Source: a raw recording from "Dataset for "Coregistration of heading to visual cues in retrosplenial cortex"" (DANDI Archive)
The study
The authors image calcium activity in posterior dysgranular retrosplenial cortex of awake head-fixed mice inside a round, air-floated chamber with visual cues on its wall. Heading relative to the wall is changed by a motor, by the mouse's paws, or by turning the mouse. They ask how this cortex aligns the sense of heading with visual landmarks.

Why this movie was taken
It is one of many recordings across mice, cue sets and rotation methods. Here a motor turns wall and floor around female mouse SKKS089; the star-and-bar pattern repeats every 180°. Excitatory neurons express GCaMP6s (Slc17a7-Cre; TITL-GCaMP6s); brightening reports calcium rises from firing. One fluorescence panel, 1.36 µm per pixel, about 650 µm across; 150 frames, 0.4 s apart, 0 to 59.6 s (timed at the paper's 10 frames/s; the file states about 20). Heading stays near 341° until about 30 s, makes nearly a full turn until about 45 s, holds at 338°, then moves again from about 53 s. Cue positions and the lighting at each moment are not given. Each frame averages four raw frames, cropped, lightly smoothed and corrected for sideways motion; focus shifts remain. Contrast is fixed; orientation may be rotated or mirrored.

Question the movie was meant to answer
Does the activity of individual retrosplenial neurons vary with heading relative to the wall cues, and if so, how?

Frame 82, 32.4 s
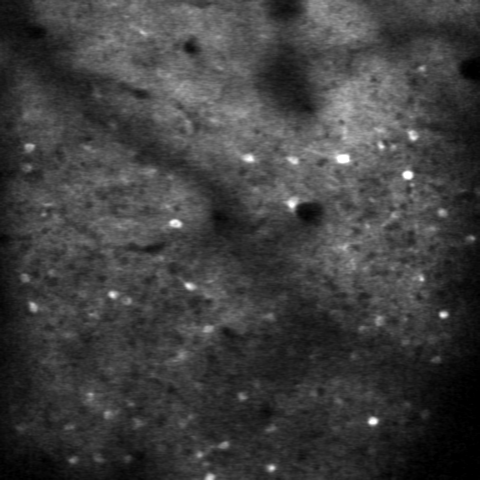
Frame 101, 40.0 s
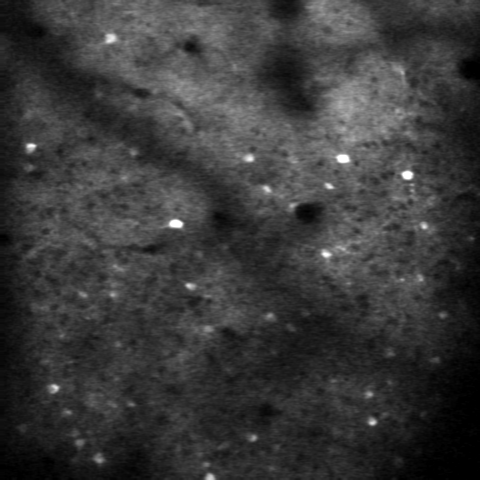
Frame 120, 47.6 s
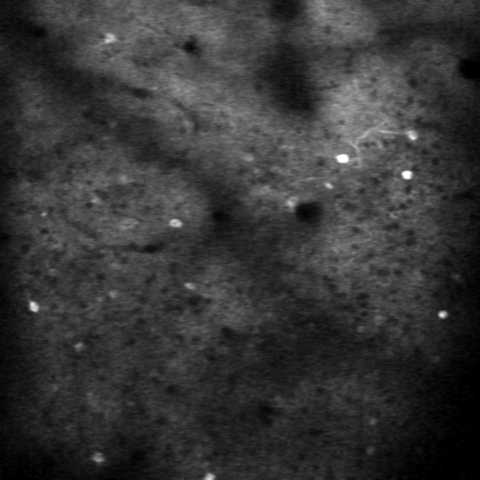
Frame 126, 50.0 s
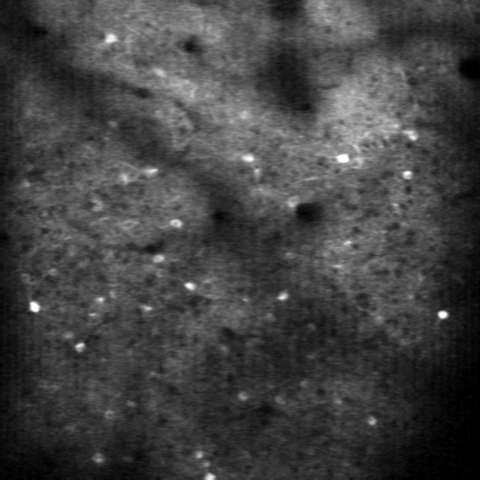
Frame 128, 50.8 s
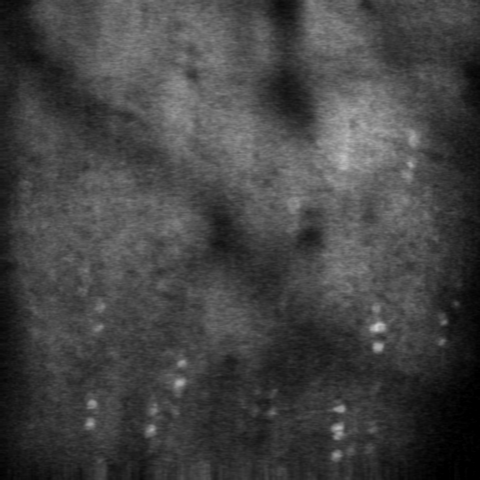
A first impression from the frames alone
The focal plane makes an out-and-back excursion nearly matched to one wall rotation, a possible heading-locked artefact. Seen: vessel and dark-spot patterns move away from about 32 s, are furthest near 41 s and come back by about 46 s, while the wall turns from about 30 to 45 s. At 59.6 s, about 6.6 s into the second rotation, the elongated upper-left vessel and the visible cells (upper-left soma, left cell, soma near the vessel junction) resemble about 37-39 s at least as much as 0 s. Inference: rotation may tilt or push the brain through the floor, the mouse's posture or the motor. Such a path would give one false peak per turn to a cell at the far plane and two to a cell at an intermediate plane, copying the two tuning types the experiment tries to separate. Depth also shifted with heading still, so coincidence is possible.

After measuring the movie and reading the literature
Brain shifts out of focus during one turn
While the motor made its first turn, the brain image slid slightly to another depth and only partly came back; since it differed at the same heading before and after, and shifts also happened with the wall still, ordinary movement or drift explains it better than heading, though a small heading-linked part is not excluded.

The brain of a head-fixed mouse moves under the objective, and a single-plane movie cannot correct movement along the optical axis. If that movement followed the chamber's heading it could imitate tuning. The decisive test, depth against heading over many light and dark turns with a z-stack, cannot be run here: this excerpt holds one complete turn.

The observation holds. With active cells masked, vessels and cell shadows start to change within 1-2 s of motor onset, are furthest at 41 s, and go back. Two of two small-vessel boxes and two of two texture regions agree; sideways shifts are mostly below 0.35 px. Two details change: the peak comes at about two thirds of the turn, and at 46 s the image is half back. The excursion exceeds all 33 rest windows, but only 1.5 times the largest. Averaging four raw frames, rigid shifting and fixed contrast cannot create a 15-s, field-wide change (inference); dropping moiré frames changes nothing. The excerpt does hide later turns.

The heading-locked reading is weak, not excluded. At nearly the same heading, the index is about 0 before the turn and 0.36-0.50 in 8 of 8 frames afterwards, so heading alone cannot explain it; heading plus drift could. A larger disturbance starts at 49-51 s with the wall still. Of four multi-turn movies, two (645, 654) show no significant locked change in tests that recover an injected one of this size. One (629) shows a weak once-per-turn component, about 0.3 times this one in absolute contrast, in 18 of 22 tiles; dim tuned cells or depth could give it. The same mouse's six-turn movie (633) is inconclusive: one statistic is positive, the shared components are not, and the per-turn test is insensitive. In 621 the image also changes at fixed heading long after the motor stops, which favours plain drift.

Effects on cells are untested. Of 247 cell-sized spots, 105 correlate with the index beyond 0.5 in size, against 6% under time shifts, but one turn cannot separate depth, heading and movement. The left cell flares at rest, and the upper-left soma stays bright at 49-50 s when the plane is mostly back. The two-peak prediction is geometry, not seen.

The paper registers X-Y only, and no depth check was met in the passages read. Its controls argue against depth as the main source of tuning, though loss of heading tuning over a false floor alone would not. The nearest opened paper, PMC7318612, reports running-linked shifts up to 5 µm; only the setting is new.

Best reading, about 55%: ordinary axial motion at floor onset with slow relaxation. Plain drift is next, about 28%. Neither cause is seen directly.

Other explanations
1. Coincidental drift or relaxation, about 28%. For: rest windows reach 0.29 against 0.44; in 621, after the motor stopped near 16 s, the distance from the late mean falls from about 0.40 at 24 s to 0.14 at 47 s with heading fixed, a change of similar relative size. Against: onset with the motor.
2. Depth locked to heading (reader's version), about 12%. For: 629 has a replicated once-per-turn component (p 0.007-0.054 over masks, 18 of 22 tiles positive, not removed by regressing brightness), in absolute contrast 0.008-0.009 against 0.029 here, about 0.3 times; relative to its faint remaining texture it ranges from 0.26 to 1.1, and a check gave 0.53. In 633 one statistic gave p 0.007-0.02. Index 0.44-0.49 at heading about 64-90° in turn two against 0.52-0.62 in turn one. In 654 the second and in 629 the third of 12 shared components reached p 0.00 and 0.01 uncorrected. Against: different index at the same heading; 645 and 654; pairwise agreement between turns in 629 is low (0.02-0.19) and its map is patches of roughly cell size, which dim tuned cells could give (inference).
3. Activity or neuropil mimicking a plane change, under 4%: both vessel boxes show it.
4. Sideways slip, warping or processing, under 3%: local shifts small; moiré-free frames agree.

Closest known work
Nearest opened: PMC7318612 (Ryan 2020, opened in part). Same: axial shifts in head-fixed two-photon imaging linked to behaviour (running), commonly up to 5 µm and never above 8 µm, altering apparent running correlations of synapses; it says somata change relatively little for a few µm. Differs: treadmill, visual cortex, dye-filled vessels and reference volume. What is left as new: one example in a motor-turned floating chamber, roughly as long as one turn; no new principle. PMC7906988 (floating track, opened by keyword): in-plane registration; no axial result in those passages. PMC10082791 (source), opened. PMC7187339 and PMC9518861 listed, not opened.

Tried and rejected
- Frame correlation and sharpness: dominated in 633 by a moiré interference pattern; replaced by low-passed structure. Moiré is not clearly tied to heading (R2 0.01-0.10) or to the index (r -0.11).
- First 633 mask kept almost no pixels: discarded.
- My earlier claim that all four multi-turn movies exclude a comparable locked excursion is withdrawn. A check gave observed 0.002-0.006 against 0.022-0.089 with injection, but the per-turn test is insensitive in 633 (injection of 0.45 not recovered: -0.08) and gave 0.53 (p 0.035) in 629.
- Rate-warp null (p = 0 for 633) replaced by per-turn random offsets, itself coarse with three turns.
- Activity was a weak positive control, so sensitivity rests on injected patterns, not real depth changes.
- First cell traces were mislocated; redone.

